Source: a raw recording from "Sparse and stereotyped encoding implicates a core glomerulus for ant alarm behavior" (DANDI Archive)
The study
The authors image odour-evoked calcium signals in the antennal lobe, the first smell centre of the brain, in living clonal raider ants (Ooceraea biroi). They ask how alarm pheromones are represented across glomeruli and how alike this is between individuals.

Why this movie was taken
It is one of many recordings with alarm pheromones, general odorants or paraffin oil (negative control), collected to compare odours and ants. Here a 60-day-old worker (ObirOrco-QF2, 15xQUAS-GCaMP6s, ie1-DsRed) receives the general odorant ethanol (48%) from 2.3 to 7.3 s. GCaMP6s in olfactory sensory neuron axons brightens as calcium rises. Two-photon imaging of the right antennal lobe; up is lateral, right is anterior, though the picture may be rotated or mirrored. Left panel: fluorescence, dim planes brightened. Right panel: rise over the first two volumes, black (0% or less) to white (+150%); falls are not shown, and movement or depth drift can cause speckle, patches or bright edges. Each frame is a maximum projection of 8 of 33 planes, 15 µm apart (35-140 µm deep), so depth is lost. 40 volumes, about 1.2 s apart, 0-47.18 s; 0.385 µm per pixel. Sideways shifts were cancelled plane by plane; bleaching and depth drift were not corrected. Nobody chose this recording for what it shows; it may be uneventful.

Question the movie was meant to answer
Does calcium in the antennal lobe change around the ethanol stimulus, and if so where, when and for how long?

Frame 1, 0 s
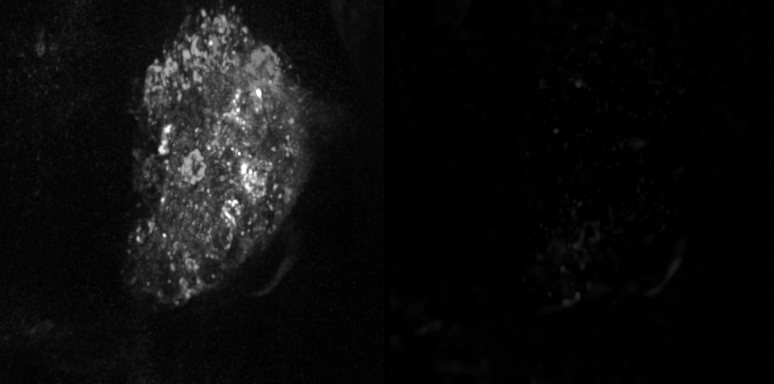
The olfactory sensory neurons of this ant are at rest, with no odour delivered yet. Their cell bodies sit in the antenna and are out of view; what fills the lobe is their axons, which end in glomeruli, the compact knots where they synapse onto projection neurons and local interneurons. Clonal raider ants have about 500 glomeruli, and in insects generally each one mostly gathers axons of neurons sharing an odorant receptor. When an odorant opens the receptor-Orco channel, the neuron depolarizes and fires, and calcium enters its terminals. GCaMP6s reports that presynaptic input, not the projection neurons' output.

The terminals already glow unevenly, in grainy tufts and several ring-shaped outlines that are probably single glomeruli with axons concentrated at the rim. This resting brightness mixes reporter amount, axon density and resting calcium, so a bright glomerulus is not necessarily an active one.

The rise map is almost empty, as expected because this volume is part of its own baseline. The faint streaks at the probably medial end, and in a strip outside the lobe, look more like slight tissue movement than firing. Ethanol, arriving at 2.3 s, will test whether a few glomeruli, many or none are recruited.

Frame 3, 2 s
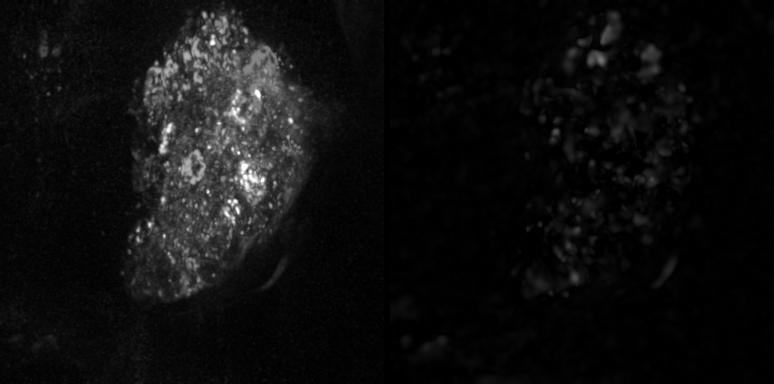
Some sensory axons at the lateral end of the lobe may be starting to take up calcium, but this is not yet a clear ethanol response. A handful of compact patches, about the size of glomeruli, rise modestly there, after almost nothing in the first two volumes. By the volume interval, this third volume falls at about 2.4 s, right at odour onset. Vapour must still reach the antenna and enter the pores of its sensilla, and spikes must travel to the terminals, so these patches would be the earliest edge of any response.

Weaker speckle appears across much of the lobe at the same moment. The ring-shaped outlines near the medial end fade, and the strip outside the lobe shifts too, so the tissue has probably moved in depth. This is also the first volume outside the baseline, so any such movement now shows as a rise. If terminals are firing, the lateral patches should strengthen and keep their shape while ethanol flows.

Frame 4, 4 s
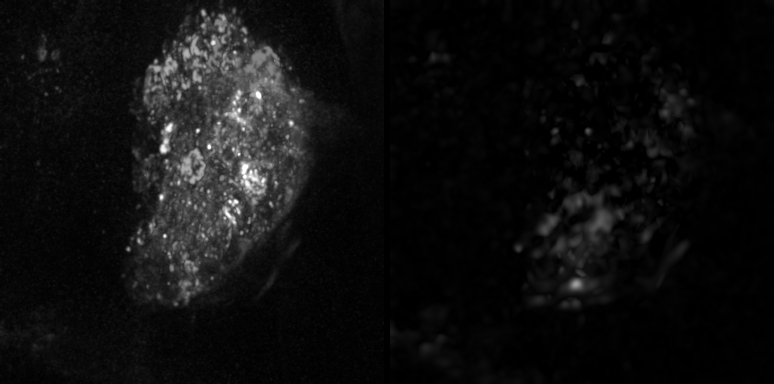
The sensory axons at the lateral end are not sustaining a calcium rise. The patches there have largely disappeared about a second into the ethanol, when a true response should be building, since GCaMP6s decays too slowly to follow such a brief blip easily. My suggestion that they might be the start of a response now looks wrong; movement in depth explains them better.

Terminals near the medial end now show a modest rise in a broad, blurred group of patches, with a fainter cluster toward the anterior edge. The timing would suit ethanol opening receptor-Orco channels in the antenna, and several neighbouring glomeruli could be taking up calcium together. But the brightest spot lies at the lobe's medial border, and the strip outside the lobe and tissue beyond it have also changed, so the medial end has probably shifted again. Ethanol-driven firing should leave these patches fixed in place and growing until about 7 s.

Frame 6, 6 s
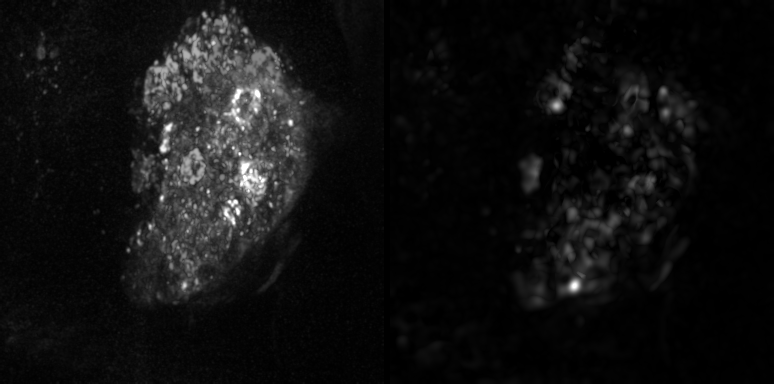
A few groups of sensory terminals are probably taking up calcium while ethanol still flows. The glomerulus-sized patch on the posterior edge, midway along the lobe, was absent at 4 s, appeared at about 5 s and has strengthened in the same place and shape; its fluorescence is now about 60% above the start. That gradual build-up is what GCaMP6s would show if one receptor class kept firing. A compact spot toward the posterior-lateral edge follows a similar course, about 30% up. The ring-shaped glomerulus in the lateral half is also starting to brighten, by about 14% overall and by more than a third along parts of its rim, while the tissue around it has changed by only a few percent. Its sharper outline may therefore come from calcium rather than movement alone.

The broad medial group does not pass the test I set: it broke up by 5 s and returned in a different pattern, so movement explains it better than ethanol. The spot on the medial border does persist, but on a moving edge. The strip outside the lobe still shifts, so some movement underlies everything here. A decline after odour offset at 7.3 s would favour firing.

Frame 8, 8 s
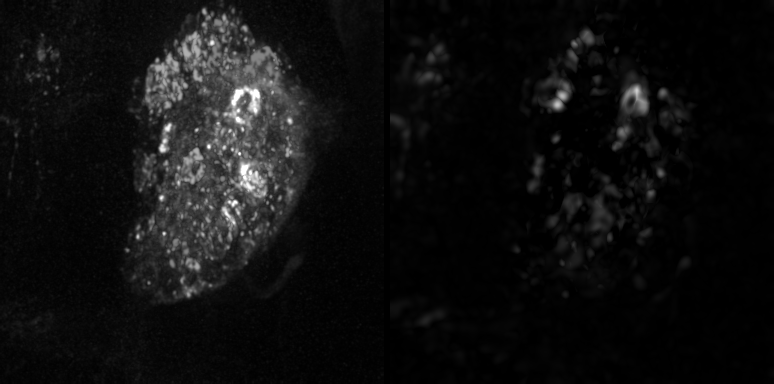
The sensory axons of the ring-shaped glomerulus in the lateral half now give the best evidence of an ethanol response. Their fluorescence has climbed in steps since about 5 s and stands about 25% above the start roughly a second after odour offset, while the tissue immediately around the ring is back at its starting level. A rise that builds through the stimulus and outlasts it slightly is what slow GCaMP6s would report, with vapour also taking time to clear. The brightening is uneven around the rim, so some displacement may add to it, but tissue movement alone should not lift this one glomerulus and spare its neighbours. The posterior-lateral spot has spread into a partial ring and is at its brightest, about 40% up, on a similar course.

The posterior-edge terminals also behave partly as an ethanol response should: their rise grew to about 70% at 7 s, then fell to about 30% by this volume. But the patch broke into weaker beads rather than dimming evenly, while the strip outside the lobe faded and tissue beyond the posterior edge appeared in the rise map. The brain probably moved at the same moment, so that offset test is not clean. The spot on the medial border vanished by 7 s, with ethanol still flowing, supporting movement there.

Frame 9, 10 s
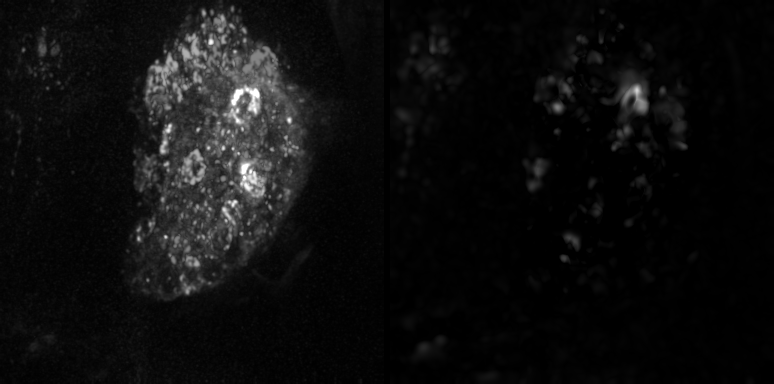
Most of the lobe's sensory terminals are falling back toward resting calcium, or the tissue is returning toward its starting depth, nearly three seconds after ethanol ended. The hazy patches across the medial half have largely gone, and the posterior-lateral partial ring has dimmed by about half. Clearing calcium would do this, but the medial group was already suspect. A ring-shaped glomerulus midway along the posterior half has also become sharply outlined in fluorescence with almost no rise, so its axons are probably back near their baseline plane.

The lateral-half ring still carries most of its rise, about 20% above the start, and has only begun to decline. It keeps nearly the same shape while its surroundings change, which supports calcium in one group of receptor-neuron axons more than a shift of the whole tissue. The rise is lopsided, and a faint haze and curved tail extend laterally and posteriorly, so a small displacement may contribute. On the posterior edge, a small clump remains in altered form, so no clean decay is visible there.

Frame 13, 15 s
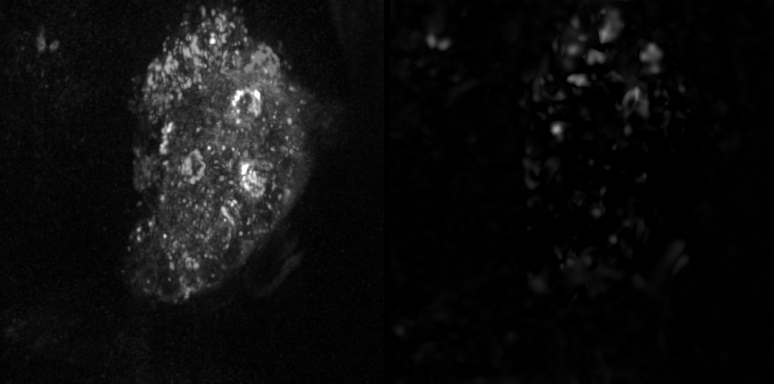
The sensory axons of the lateral-half ring are losing their calcium signal gradually, four to seven seconds after ethanol ended. Their fluorescence steps down from about 19% above the start at 11 s to 15, 6 and 3% by 15 s, with no sudden loss. That smooth decline mirrors the stepwise rise and fits receptor neurons falling silent as vapour clears, with calcium and GCaMP6s following slowly. The posterior-lateral partial ring returns to its starting level over the same seconds. What remains of the lateral-half ring is a thin, lopsided outline.

Movement continues on top of this. Several clumps of terminals at the lateral end rise at 12 s, weaken at 13 s and return at 15 s in nearly the same pattern, while a patch at the medial tip does roughly the reverse. Firing fading and returning this fast is hard to reconcile with GCaMP6s; the brain probably shifts back and forth, perhaps through muscle or gut movement. The ring does not follow those swings, which strengthens the case that its rise was calcium. A compact posterior-lateral spot stays steady from 12 s, too late to be convincing as an ethanol response.

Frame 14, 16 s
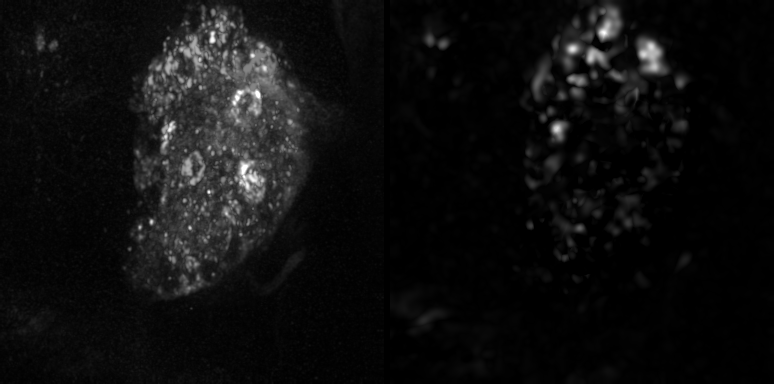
The sensory terminals at the lateral end now show their strongest apparent calcium rise so far, nearly nine seconds after ethanol ended. The clumps seen at 15 s brighten together in almost the same places, most of all the anterior-lateral one, and the posterior-lateral spot grows too. Firing in several receptor classes would keep such fixed outlines, but it would need lingering vapour or spontaneous activity to start this late.

I still favour the brain shifting in depth. A faint haze returns across the medial half, the strip outside the lobe fades, tissue beyond the posterior-medial edge appears, and curved axon-rich outlines near the medial end disappear, all within about a second. Returning to one displaced position would recreate the same lateral pattern, as at 12 and 15 s. The lateral-half ring meanwhile dims further to a thin outline, so its rise is not prolonged by this change.

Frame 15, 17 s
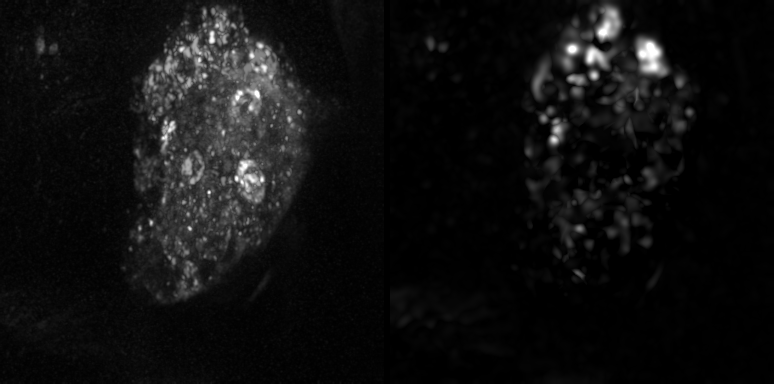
The lateral sensory terminals climb again in apparent calcium, about ten seconds after ethanol ended. The anterior-lateral clump is now the strongest rise so far, and it and its neighbours have kept their outlines since 15 s while brightening. A steady build-up in fixed shapes is what GCaMP6s would show during firing, so late or spontaneous activity is not excluded.

The rest of the lobe still points to a brain moving further in one direction. The posterior-lateral spot breaks into a row of beads, the lateral-half ring's thin outline gives way to streaks, and a ring-shaped glomerulus near mid-lobe on the anterior side shows a fuller rim. Outside the lobe the strip narrows to a short line and shifts. Firing would not redraw these outlines, whereas bringing different axon tufts into the imaged planes would. A progressive drift could also brighten the lateral clumps gradually, so their smooth growth alone does not establish firing.

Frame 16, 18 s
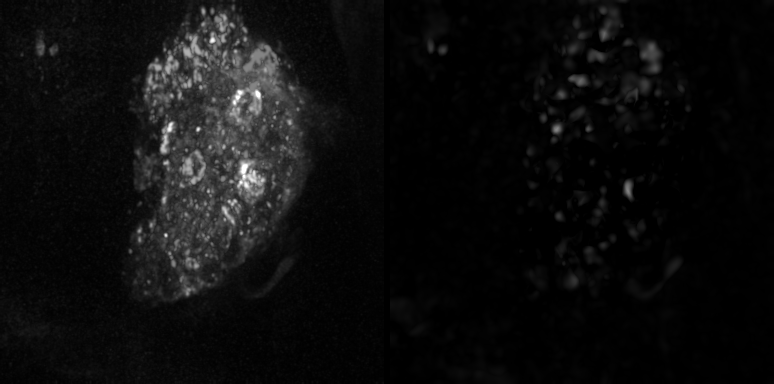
The sensory axons at the lateral end lose nearly all their apparent calcium rise in a single volume, about eleven seconds after ethanol ended. The anterior-lateral clump and its neighbours, the strongest signals so far at 17 s, fade together to faint remnants in roughly the same places. Several receptor classes could stop firing at once, but clearing so large a rise from so many terminals in about 1.2 s would be fast for GCaMP6s.

The tissue instead seems to have swung back toward its baseline depth. The strip outside the lobe lengthens again into a curve, the haze across the medial half thins, and the anterior-lateral axons look like a broader, flatter patch in fluorescence. My 17 s reading of continued movement in one direction needs correcting, because the brain probably reversed. The mid-lobe anterior ring now rises only along a crescent of its posterior rim, which suits displaced axons better than a glomerulus being activated. The lateral late rise is therefore weak evidence for odour-driven firing.

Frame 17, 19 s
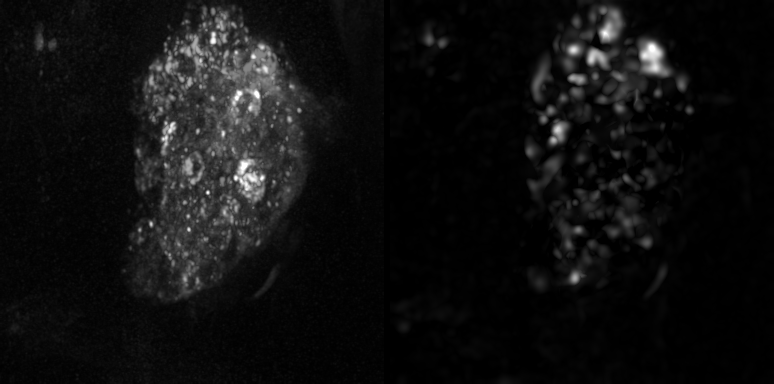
The lateral sensory terminals regain their large apparent calcium rise within one volume, about twelve seconds after ethanol ended. The anterior-lateral clump and its neighbours brighten together in nearly the same places they held at 17 and 18 s. A fresh burst of firing could raise GCaMP6s this quickly, but it would not explain the near-complete loss one volume earlier. A brain moving out of, back toward and again away from its baseline depth explains both steps.

The rest of the tissue supports this. In fluorescence, the anterior-lateral axons change from a broad, flat patch to separate beads, and the mid-lobe posterior ring becomes less distinct. The mid-lobe anterior ring loses its crescent of rise while its axons stay bright, new elongated rises line the posterior margin, haze returns medially, and the strip outside the lobe shortens. Some receptor neurons may be firing underneath, but this volume adds no convincing evidence of a late ethanol response.

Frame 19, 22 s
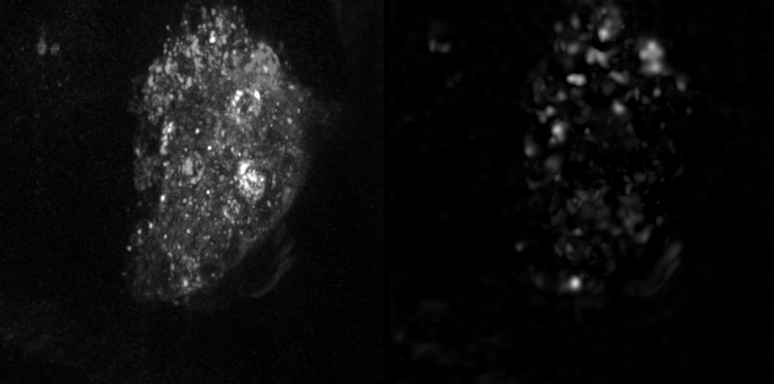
The lateral sensory terminals are probably being carried partway back toward their resting depth, rather than ending a burst of firing. The anterior-lateral clump and its neighbours strengthen slightly by 21 s, then weaken together by 22 s with their outlines largely kept. Calcium clearance could explain a partial drop like this more easily than the near-total loss at 18 s. But the anterior-lateral axons again form a broad, flat patch in fluorescence, as they did then, and the strip outside the lobe lengthens and splits into parallel lines.

The medial tip again does the opposite: its bright spot breaks up at 21 s and returns at 22 s. Tilting or depth movement of the lobe could produce that exchange; an ethanol response would not readily do so.

A small spot by the posterior rim of the lateral-half ring strengthens at 21 s and persists more weakly. Some receptor neurons might be firing there, but it follows the lateral clumps and appears over thirteen seconds after ethanol ended, so it is weak evidence for an odour response.

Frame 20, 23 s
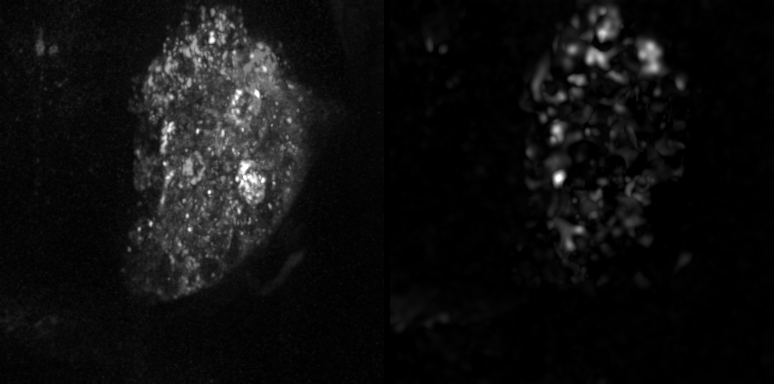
A small group of sensory terminals on the posterior margin, midway along the lobe, might be firing. A compact spot there grows from a faint speck to one of the strongest rises in the lobe within one volume. GCaMP6s can climb that fast during a burst, but this is almost sixteen seconds after ethanol ended, so any firing would more likely be spontaneous than odour-driven.

Displacement remains the simpler reading, because the brain seems to be moving away from its baseline depth again after the partial return at 22 s. The medial-tip spot disappears, a forked rise unlike a whole glomerulus appears near the posterior-medial margin, and the strip outside the lobe shrinks to a short piece as tissue beyond the posterior-medial edge emerges. The lateral-half ring also loses definition in fluorescence. At the lateral end the axon clumps largely hold their rise, one now ring-shaped, so they neither decay nor build together as a lasting response would.

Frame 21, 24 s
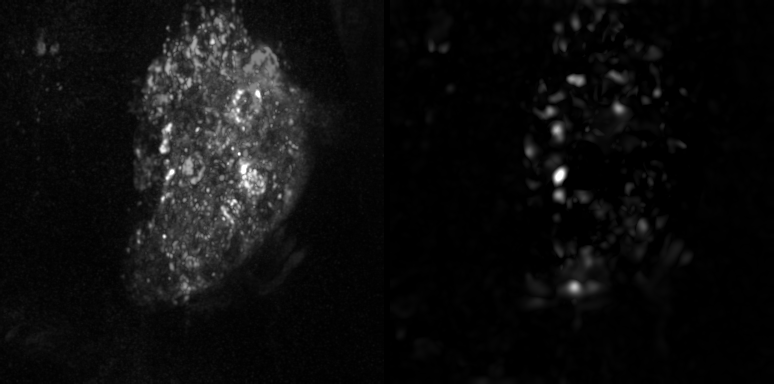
The lateral sensory terminals lose almost all their apparent calcium rise within one volume, repeating the collapse at 18 s. The anterior-lateral axons again flatten into a broad patch in fluorescence, the medial-tip spot returns, and the strip outside the lobe lengthens into parallel lines. A brain swinging back toward its baseline depth explains this reversal better than many receptor classes falling silent together.

The posterior-margin terminals do not follow that swing. The compact spot from 23 s stays in place and strengthens, its neighbour on the lateral side persists, and another appears just medial to it, while the axons there show brighter beads in fluorescence. This makes local firing somewhat more plausible than I allowed at 23 s, though probably spontaneous, nearly seventeen seconds after ethanol ended. The main spot has also elongated, so a tilt bringing marginal axons into the imaged planes remains possible. If GCaMP6s is reporting firing, the spot should fade gradually without changing shape.

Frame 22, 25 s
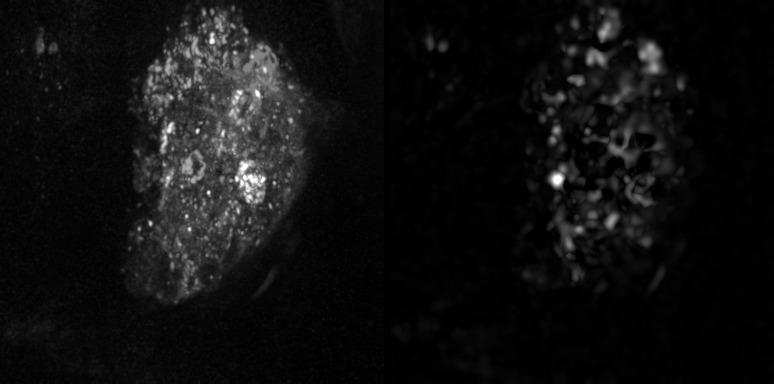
The lobe has probably swung away from its baseline depth again, so the renewed rise in the lateral sensory terminals is poor evidence for firing. The anterior-lateral clump and its neighbours recover within one volume, while the medial-tip spot vanishes and the strip outside the lobe contracts to a short piece, the same exchange as in earlier swings. Near mid-lobe, a branching rise now surrounds dark gaps, and the anterior ring rises along curved parts of its rim. Odour-driven input should fill whole glomeruli, so these shapes better suit axon-rich borders moving into the imaged planes.

The posterior-margin spot stays strong, but it does not pass the test I set at 24 s. It has turned from elongated to round and shifted slightly medially, its medial neighbour has gone, and its lateral one has shrunk to small beads. Some spontaneous firing could persist beneath the movement, but I now give it less weight than at 24 s.

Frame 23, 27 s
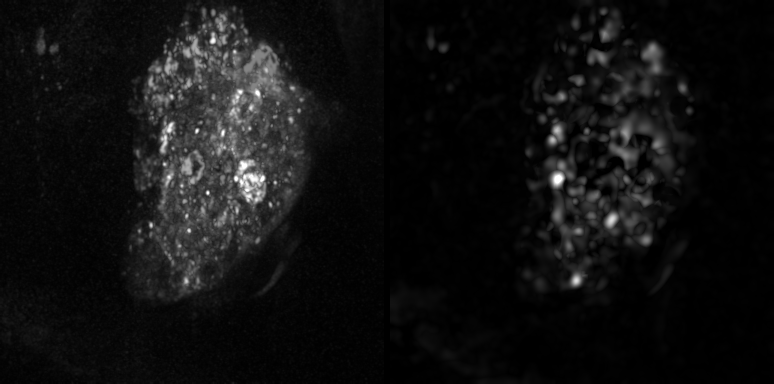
The lobe has probably settled partway back toward its baseline depth, much as at 22 s, rather than its sensory terminals responding late to ethanol. The medial-tip spot returns brightly and the strip outside the lobe widens into parallel lines, yet the lateral clumps keep their outlines and dim only slightly. The anterior ring's curved rise breaks up while its axons stay bright, and the branching rise around dark gaps becomes hazier.

The posterior-margin terminals again fail to follow this movement. The main spot has stayed strong through four volumes and this time stays round and in place, while the pair of beads lateral to it brightens. An elongated spot in the medial half also strengthens without changing shape. Continued firing in a few receptor classes would fit, though about nineteen seconds after ethanol ended it would probably be spontaneous. A lasting displacement of small axon tufts would look the same, so neither is established.

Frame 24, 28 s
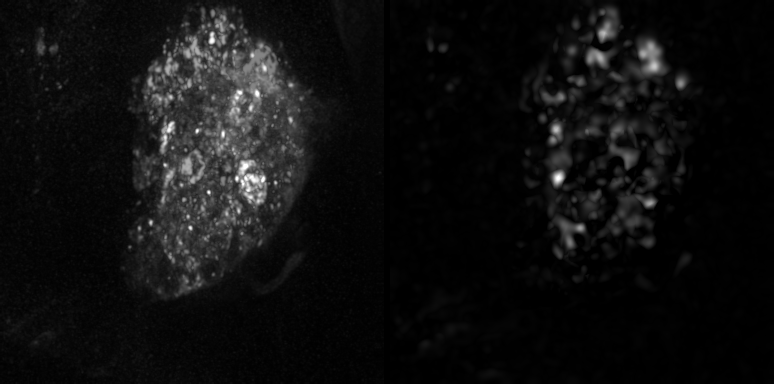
The lobe has probably swung away from its baseline depth once more, about twenty-one seconds after ethanol ended. The lateral sensory terminals brighten together, the anterior-lateral clump separating into beads in both rise and fluorescence. At the same time the medial-tip spot vanishes, the strip outside the lobe contracts to a short piece in the rise map, and the forked rise near the posterior-medial margin reappears much as at 23 s. Returning to one displaced position would recreate that fork; a single glomerulus receiving odour input would not take that shape.

The elongated spot in the medial half, which I counted at 27 s as possible continued firing, disappears within this one volume. That is fast for GCaMP6s, so displacement now explains it better.

The posterior-margin spot remains the exception, strong for a fifth volume although slightly smaller and less round, with its lateral beads persisting. Spontaneous firing in those axons is still possible, but a small tuft held out of its baseline position would look much the same.

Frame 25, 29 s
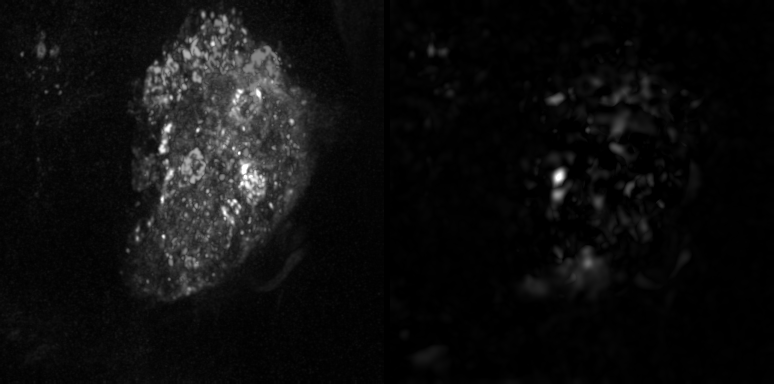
The lobe has probably swung back toward its baseline depth, and the lateral sensory terminals lose almost all their apparent calcium rise within one volume, about twenty-two seconds after ethanol ended. This is the third such collapse, after 18 and 24 s, and again too abrupt for many terminals clearing GCaMP6s together. The anterior-lateral axons flatten into a broad patch in fluorescence, the lateral-half and mid-lobe posterior rings regain sharp outlines, and the forked rise gives way to a haze at the medial tip.

The posterior-margin spot survives the swing and remains the strongest rise, for a sixth volume. But it has elongated, its lateral beads have gone and a medial neighbour has appeared, much as at 24 s, so those companions depend on brain position. The main spot's persistence in both positions keeps sustained, probably spontaneous, firing possible; a lasting local shift of bright axons could do the same.

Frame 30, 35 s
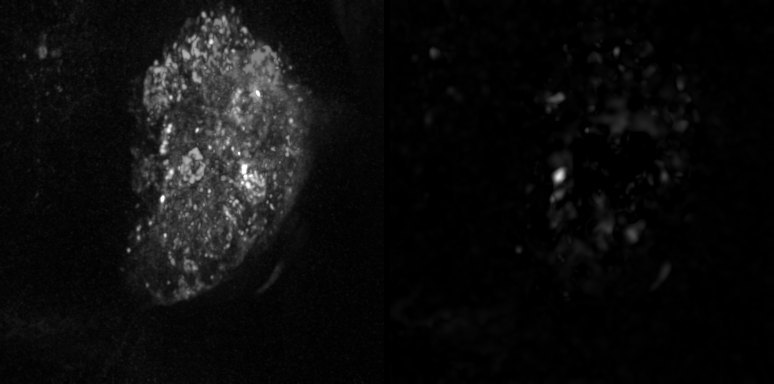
The sensory terminals at the lateral end do not regain their apparent calcium rise through 35 s, so the large swings seen since about 16 s have probably subsided, leaving smaller shifts. The strip outside the lobe still changes shape, the medial haze flickers and then disappears by 34 s, and the lateral-half ring blurs in fluorescence while the mid-lobe posterior ring stays crisp. That uneven change suggests a slight tilt rather than a full return to the starting position.

The posterior-margin spot now comes closer to the test I set at 24 s: it keeps its place and oval shape, dimming slightly by 35 s as its medial neighbour weakens. Slowly waning, probably spontaneous firing would fit, but bleaching or slow settling of displaced axons could also dim it.

A rounded, glomerulus-sized patch in the anterior-medial lobe peaks at 33 s, then persists more weakly. Some receptor neurons may have fired there, but about twenty-six seconds after ethanol ended this is poor evidence for an odour response.

